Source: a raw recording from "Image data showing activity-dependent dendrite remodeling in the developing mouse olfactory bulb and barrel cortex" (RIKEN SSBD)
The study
Two-photon calcium imaging of the mouse olfactory bulb in the first postnatal week, when mitral cells prune their primary dendrites to a single glomerulus. The set includes recordings without stimulus and amyl acetate odour trials at P6 in a control pup or OSN-TeNT pups.

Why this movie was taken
It is one of several odour trials in living P6 OSN-TeNT pups, whose olfactory sensory neurons express tetanus toxin light chain, a blocker of transmitter release. GCaMP6f is in mitral/tufted cells (dendrites; glomerular layer inferred). Left: fluorescence in grey. Right: dF/F of the same field, black (0 or less) through purple and orange to pale yellow (0.3 or more), a proxy for calcium rises, against a running 120 s median, so slow or lasting changes are reduced. One plane, 509 x 509 µm; 531 frames, 1.128 s apart, each the mean of 2 scans, covering 0 to 599 s. Odour lasted some tens of seconds; its times, number and exact dilution are uncertain, and whether the pup was awake is not recorded. Motion and bleaching are uncorrected: movement and focus drift alter both panels, and fine speckle is noise.

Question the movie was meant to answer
Does calcium change in mitral/tufted cell dendrites during an odour trial in an OSN-TeNT pup, and if so, where and when?

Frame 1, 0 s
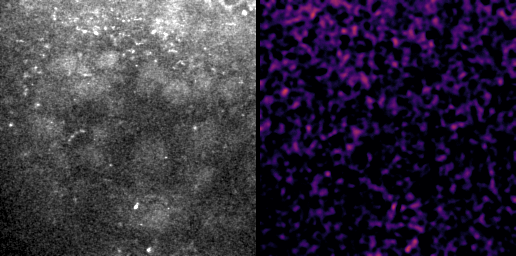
The system is the input stage of a newborn mouse's olfactory bulb. Mitral and tufted cells send primary dendrites into glomeruli, where they branch into tufts and normally receive glutamate from sensory axons that share one odorant receptor. At P6 many mitral cells are still pruning extra dendrites to keep a single glomerulus. In other neonatal bulbs, mitral cells also fire spontaneously: as waves crossing glomeruli at P1-2, but from about P3 as a patchwork in which glomeruli activate separately, driven by glutamate signalling among their own dendrites (PMC11873734).

In this pup, tetanus toxin light chain cleaves VAMP2 in the sensory neurons, so their axons can fire but should release little transmitter. The amyl acetate trial therefore tests whether odour still reaches the mitral/tufted dendrites, and whether the dendrites are active without that input.

Resting GCaMP6f fluorescence shows hazy, rounded patches roughly 30–70 µm across, probably glomerular tufts, so the dendrites appear to have gathered into glomeruli despite the block. The small bright points could be strongly labelled processes or autofluorescent material.

The dendrites show no organised calcium rise now: dF/F is fine speckle that fills no whole patch, as expected from noise. This fits a quiet moment, but one frame cannot show whether the network is silent or between events.

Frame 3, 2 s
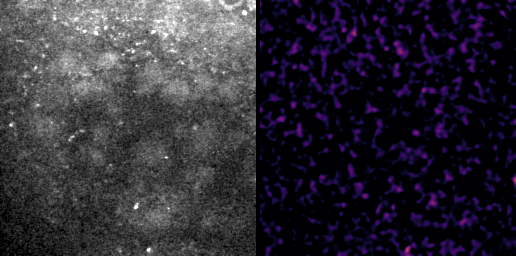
The mitral/tufted dendrites stay quiet over these two seconds: no glomerular tuft shows a calcium rise that fills it and persists, and the resting GCaMP6f patches keep their places. The dF/F speckle rearranges from frame to frame, as noise would, whereas GCaMP6f signals in a whole tuft usually take several hundred milliseconds or more to decay and should keep the tuft's outline.

One refinement to the first note: the speckle at 0 s was denser across the upper part of the field, and it thinned by 1 s. Because this faint excess ignored glomerular borders, it is more likely a start-of-recording effect, such as early bleaching or settling focus, than the tail of a network wave, though a weak diffuse wave cannot be excluded. A brief dF/F spot at 1 s sits on a compact bright point, so slight movement probably explains it.

Two seconds of quiet sets a short baseline, but says nothing yet about how well the block works.

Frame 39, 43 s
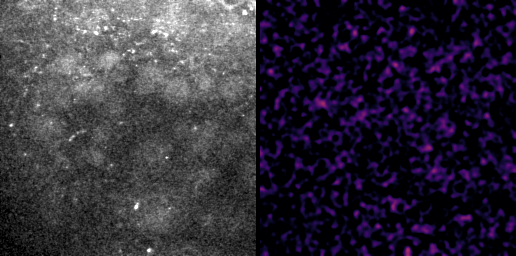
The mitral/tufted dendrites still show no clear calcium event over these 41 s. No glomerular tuft lights up as a unit, and the resting GCaMP6f patches keep their layout and roughly their brightness. If odour was already present, which is unknown, it has not driven a strong tuft response. That would fit blocked sensory release, but so would a pre-odour baseline or glomeruli not tuned to amyl acetate.

The closest candidate is a weak cluster at 36 s over part of the central tuft. It fades within about two seconds and barely exceeds the speckle, so I do not count it. A much brighter dF/F spot at 12 s is a single point in a single frame, too small and brief for a tuft and probably detector noise.

The faint signal thickens across the field at 15–16 s and again by 43 s but ignores tuft borders. Slight movement or focus change is probable, though weak diffuse network activity remains possible. Neither surge reaches the excess at 0 s, which faded within about 3 s while resting fluorescence fell by a few per cent. A start-of-recording effect, such as early bleaching or settling focus, therefore still explains that first frame best.

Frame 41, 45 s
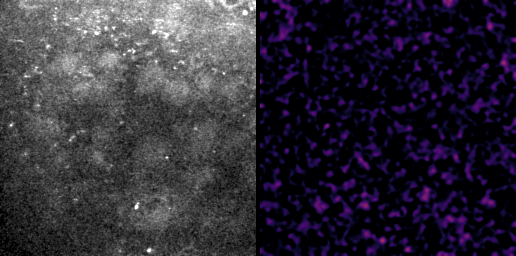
The mitral/tufted dendrites remain without a clear calcium event: no tuft brightens as a unit between 43 and 45 s, and the small dF/F spots do not hold their places from one frame to the next. The diffuse excess noted at 43 s has already thinned by 44 s. It never took the outline of a tuft, which still favours movement or noise, although GCaMP6f can also decay within about a second, so a weak, brief network event is not strictly excluded.

The large tuft low in the field keeps its internal structure: a small dark crescent bordered by a brighter rim, probably a vessel or unlabelled cell bodies lying within the tuft. The crescent looks deeper at 45 s than at 43 s, but single frames vary by about this much from noise, so the difference is not good evidence that the tissue moved in depth. Weak dF/F specks near the rim need not mean calcium entry, and nothing here yet marks odour arrival.

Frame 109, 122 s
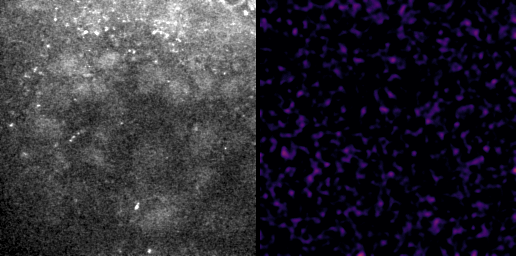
The mitral/tufted dendrites stay without a clear calcium event through 122 s: no glomerular tuft brightens as a unit, and the resting GCaMP6f patches show no lasting rise that the running median might have hidden; most dim by a few per cent. A small dF/F cluster at 58 s over part of an upper-left tuft, near a bright process, lasts one frame and is no stronger than patches seen elsewhere in many frames. A longer-lived cluster at 55–57 s lies on the crowd of bright points above the upper row, where small movements readily create false signals.

A strong response filling a tuft for several seconds would have stood out in this interval; activity that is weak, or lasts a second or less, could still hide in the speckle. Without the odour time, this quiet could be baseline or blocked sensory input.

Diffuse dF/F is thickest until about 60 s and then thins without following tuft borders. The low tuft keeps its dark crescent throughout. A beaded process, probably a thin neurite, loses about a third of the brightness of its inner end by 122 s, as it would if that end slid slowly out of the plane; retraction is less likely while the rest of the chain stays in place.

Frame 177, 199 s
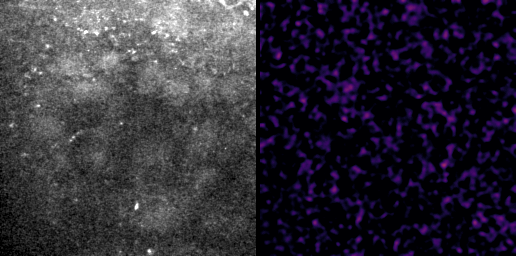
The mitral/tufted dendrites still give no convincing calcium event up to 199 s, but one tuft now deserves watching. At 199 s a weak dF/F cluster, roughly 40 µm across, overlies a tuft in the upper-left group. Unlike most earlier specks it approaches tuft size, as it would if many dendritic branches shared a small calcium rise. It was absent one frame earlier, does not visibly brighten the resting GCaMP6f patch, and is no stronger than patches that appear somewhere in the field in many other frames, so slight movement or noise remains the likelier cause. A rise that holds this outline in the next frames would favour real activity.

Similar clusters at 173 s, one near this tuft and one low in the field over no clear tuft, were gone by 186 s. The overall speckle flickers within seconds rather than building up: it is thick at 154 s, sparse at 156 and 170 s, and moderate at 173 s, always without following glomerular borders. No strong odour response sustained for tens of seconds appears, though without the odour time this cannot be credited to the tetanus-toxin block.

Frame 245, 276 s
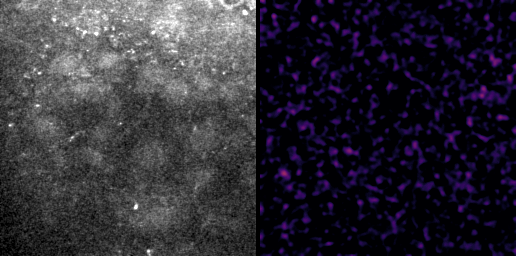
The mitral/tufted dendrites remain without a clear calcium event through 276 s, and the tuft flagged at 199 s does not support real activity: its weak cluster fades in the next frame, about a second later, with no hold of the tuft outline. A very brief transient could behave this way, so this weakens the candidate without excluding it.

At 276 s a similarly weak cluster lies over part of a tuft at the right end of the upper row, with no matching rise in resting GCaMP6f. Speckle elsewhere flickers, thick at 226 and 231 s and sparse at 227 and 233 s, without following tuft borders. The brightest dF/F spots, at 245 and 267 s, are isolated points lasting a single frame, so they probably come from the detector rather than from dendrites.

The central and low tufts keep their form: the low tuft still has its dark crescent, and the rounder look of the central tuft at 276 s is within frame-to-frame noise. Nearly halfway through the trial, no strong, sustained odour response has appeared. Blocked release would fit, but odour timing and tuning remain unknown.

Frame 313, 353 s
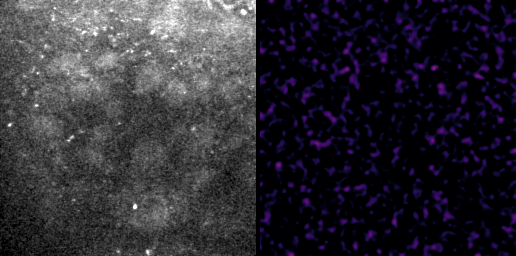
The mitral/tufted dendrites still show no convincing calcium event through 353 s, but fluorescence rises diffusely from about 277 to 294 s, the longest such episode so far. Resting GCaMP6f gains about 7% in the central tuft and 4–8% in the darker tissue around it, while several brighter tufts change by less than 2%. Movement of the tissue, or of something shading it from above, would fit this pattern better than glomerular input; a weak diffuse network signal is not excluded.

Within this episode two compact dF/F clusters appear, one at 292 s over the lower part of the upper-left tuft group and one at 293 s beside the upper-row tufts. They are as strong as any local signal yet, but each lasts a single frame of about a second and fills no tuft. The weak cluster of 276 s does not keep its outline, and another at 314 s is equally brief.

Between about 337 and 350 s the plane probably shifts: the middle of the beaded process dims by nearly half while its end bead brightens, and the central tuft loses about 6% together with the tissue below it. dF/F is correspondingly sparse at 340 s. Any odour presented here evoked no strong, sustained response, but its timing and the glomeruli's tuning remain unknown.

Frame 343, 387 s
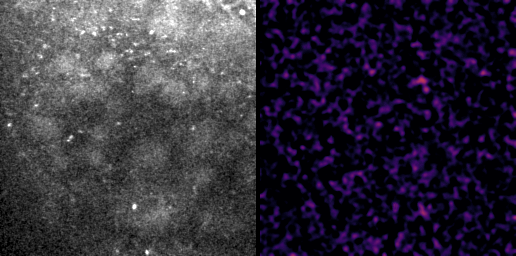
The mitral/tufted dendrites stay quiet from 358 to 381 s, then show a compact candidate for a calcium rise at 387 s. The dF/F cluster, roughly 30 µm across, lies where two neighbouring tufts meet in the upper row and is about as strong as the brief cluster of 292 s. Weaker clusters overlie parts of the central and low tufts. A brief event shared among glomeruli could produce this, perhaps through dendritic glutamate signalling, which needs no sensory release; sensory input that escapes the block is another possibility.

I still do not count it as an event: the main cluster fills neither tuft, is absent one frame earlier, and comes as speckle thickens in the tissue between tufts. Resting fluorescence also climbs across the field between about 370 and 385 s. It rises most around the central tuft and in the tissue just below it, the same places that dimmed together at 337–350 s, which suits tissue moving back better than calcium entering one glomerulus. The low tuft keeps its dark crescent throughout. If the clusters hold or spread to tuft outlines, real activity becomes more likely. No sustained odour response is visible.

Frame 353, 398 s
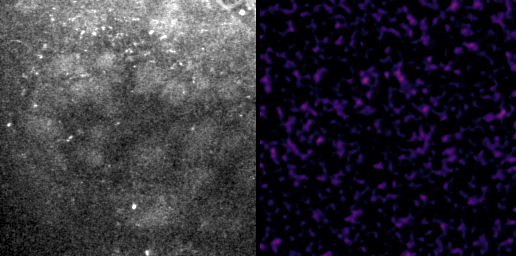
The mitral/tufted dendrites show no tuft-wide rise after 387 s, and that candidate loses most of its support. The compact dF/F cluster between the two upper-row tufts falls to less than half in the next frame, about a second later, and neither it nor the weaker clusters over the central and low tufts spread to tuft outlines or return by 398 s. A brief GCaMP6f transient could fade that fast, so a short network event is not excluded, but input lasting several seconds would have persisted.

Slow movement remains the background to all this. A thin curved process in the upper-left tuft group has been standing out more and more since about 340 s and is still gaining contrast at 398 s, as it would if the drifting tissue were carrying it into the plane. New outgrowth is unlikely, because the process gains contrast along much of its length.

A faint diffuse patch at the edge of the low tuft at 396 s disappears by 398 s, so I do not count it. No sustained odour response appears here, though whether odour was present is unknown.

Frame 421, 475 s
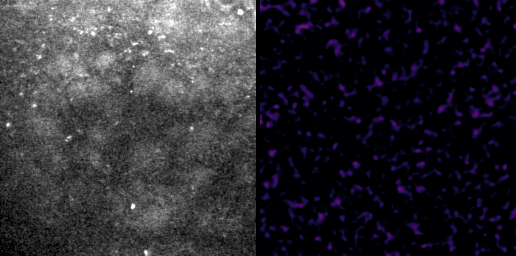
The mitral/tufted dendrites again show no convincing calcium event from 398 to 475 s, although two weak candidates fall on tufts. At 424 s a dF/F cluster overlies part of the upper-left tuft group, which was also flagged at 58 and 199 s. A short bright process lies there, so movement could explain it. At 436 s another cluster lies near the junction of the two upper-row tufts, close to the 387 s candidate. Each lasts a single frame. Recurrence near the same tufts leaves weak spontaneous activity possible, but brighter tissue that moves would also produce repeated false signals. A far brighter spot at 439 s, near the left edge, is one point in one frame and fits detector noise rather than a dendrite.

The curved process at the upper left keeps gaining contrast through 475 s, and the tissue slides sideways by about 3 µm over the interval. Steady drift that brings the process into the plane explains this better than neurite growth. By 475 s dF/F is sparse across tufts and surrounding tissue alike, and no sustained odour response is visible.

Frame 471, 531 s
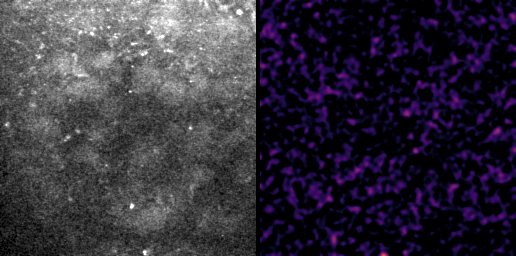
The mitral/tufted dendrites still show no tuft-wide calcium event through 531 s. Diffuse dF/F flickers rather than staying raised: it is sparse at 475 and 484 s, thicker at 495 s, sparse again at 519–520 s and dense at 530–531 s. Because each thickening crosses tufts and the darker tissue between them alike and lasts only a second or two, synchronised glomerular input is unlikely; a weak, diffuse network signal remains possible.

The tissue keeps drifting: by 531 s bright points have shifted together by about 2 µm since 475 s, and the curved process at the upper left stands out more strongly still. Steady entry into the plane explains this better than growth.

Local clusters do not persist. One at 522 s lies near a bright point between the upper-row tufts, where movement is a ready explanation. Another at 531 s only partly overlies the upper-left tuft group and needs to hold in later frames. No strong, sustained odour response is visible, so sensory block remains plausible but untested by this quiet alone.

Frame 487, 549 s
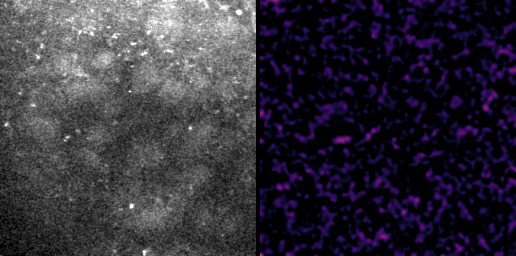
The mitral/tufted dendrites again show no tuft-wide calcium event. The diffuse dF/F excess at 530–531 s thins within a frame, at 532 s, and is sparse by 537 s. So rapid a change across tufts and darker tissue alike fits a short fluctuation in the recording or slight movement, although a weak diffuse network signal could also decay this quickly. The speckle thickens again at 540 and 547–548 s without following tuft borders.

The upper-left cluster of 531 s does not hold. A loose cluster at 535 s, roughly 40–50 µm across, lies between a small tuft left of centre and the central tuft, then vanishes by 537 s. An elongated spot at 549 s, absent at 546 s, sits beside the same small tuft and close to bright points, so slight movement or noise could produce it; persistence would favour dendritic calcium entry. No sustained odour response is visible.

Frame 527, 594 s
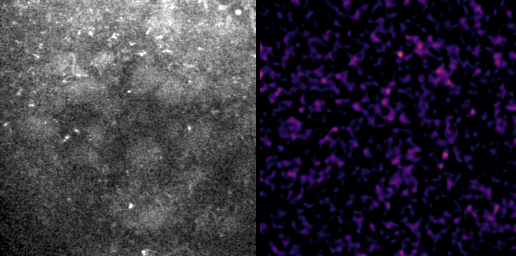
The mitral/tufted dendrites show no convincing calcium event up to 594 s, though two tufts carry weak candidates in this last view. The elongated dF/F spot of 549 s is gone in the next frame; small spots beside that tuft at 557 s are gone by 564 s. Several labelled points there, including one end of the beaded process, brighten steadily over this interval, so structures moving into the plane can explain lasting spots, while the 549 s spot itself was probably noise.

From about 591 s dF/F thickens widely. At 594 s a cluster about 40 µm across overlies part of the far-left tuft, and a looser one spans the central tuft and tissue below it. Shared dendritic activity is possible: resting GCaMP6f in the central tuft is up by about 6% in this frame, but the darker tissue below it is up by more. Two of the strongest spots sit on bright points, one of them already raised at 587 s, as small movements would produce.

No strong, sustained odour response appeared up to now. Blocked release would fit, but so would untuned glomeruli or weak odour delivery; only comparison with a control pup could separate these.

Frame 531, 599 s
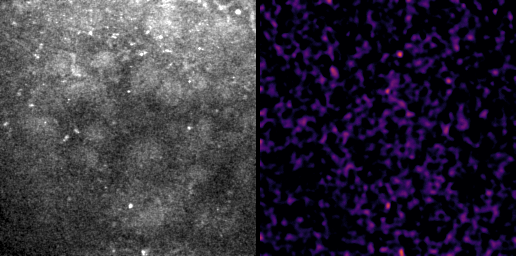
The mitral/tufted dendrites end the recording without a convincing tuft-wide calcium event. The cluster over the far-left tuft is gone by 596 s and does not hold. The signal over the central tuft breaks up at 596 s, then reappears at 597 s as diffuse patches that spread into the tissue below and never keep the tuft's outline. Resting GCaMP6f does rise there, by about 8% in the central tuft over the last two seconds, but the darker tissue above and below rises by about as much or more. The same stretch of tissue also brightened at 277–294 s. Weak diffuse activity is possible, but movement of the tissue, or of something shading it, fits a rise that ignores glomerular borders better.

The spots that do recur sit on compact bright points, including those in the upper row and beside the low tuft, so small movements probably cause them.

The answer for this trial is therefore limited: no strong, sustained, tuft-wide response appears, while weak or brief activity remains unresolved. Blocked transmitter release is a plausible cause, but unknown odour timing, glomerular tuning and tissue movement prevent attributing the quiet to tetanus toxin without control pups.

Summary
Mitral and tufted cells send primary dendrites into glomeruli, where their tufts normally receive glutamate from sensory axons. In this P6 pup, tetanus toxin should stop most of that release, so calcium rises would need residual input or activity within the bulb, such as glutamate exchange among dendrites. Resting GCaMP6f shows rounded patches, probably tufts, whose layout persists from 0 to 599 s.

The dendrites showed no convincing tuft-wide calcium event. Weak clusters over or beside tufts (for example 58, 199, 292, 387, 424 and 436 s) lasted about one frame. Diffuse dF/F flickered within seconds, partly on a regular 4.5 s rhythm that recurs in other recordings of this set from two pups, so it probably comes from the setup. Longer diffuse rises at 277–294 s and from about 591 s affected the central tuft and the darker tissue around it alike. Resting fluorescence also crept up after about 270 s, by 2–25% in tufts and 12–20% in the darker tissue, a change the running median largely hides. The tissue meanwhile drifted by roughly 10 µm, mostly after 353 s; a curved process at the upper left came steadily into view, and the plane probably shifted at 337–350 s. Movement and noise explain most weak signals better than dendritic calcium entry.

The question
Partly answered. No tuft showed a strong rise lasting several seconds. The absence is meaningful because another odour trial of the same pup (Image0010) contains a clear one: a region about 58 µm across brightened by roughly 35% between 474 and 487 s. Nothing like it occurs here. Weak activity, rises of a second or less and slow changes remain unresolved, because of noise, drift and the running median. The odour time is unknown, so no "when" can be assigned. Blocked release is plausible, but untuned glomeruli or weak odour delivery would look the same without control pups.

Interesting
1. Glomerulus-sized tufts are present despite the expected block. Dendrites may gather into glomeruli without normal sensory release. I am fairly confident of the patches, but not that each is one normal glomerulus. Test: trace single mitral cells and stain sensory axons in OSN-TeNT and control littermates, checking toxin expression and VAMP2 loss.

2. No strong spontaneous event was seen here, although awake neonatal bulbs at this age show patchwork activity of single glomeruli that arises within the bulb and survives naris closure (PMC11873734), so a block of sensory release should spare it. The event in Image0010 shows that this pup's bulb can still produce a local rise, though odour cannot be excluded as its cause. Brain state or the plane might explain the quiet here. Confidence is low. Test: faster, motion-corrected recordings without odour, comparing genotypes, with brain state monitored and glutamate receptors blocked.

3. Weak candidates recur near the upper-left tufts (58, 199, 292, 424 s) and the upper-row junction (293, 387, 436 s). These could be small local dendritic events, but most are no stronger than patches found somewhere in the field in many frames, and bright processes nearby are moving. Test: add a calcium-insensitive red marker and image several depths; true calcium rises should appear only in GCaMP6f.

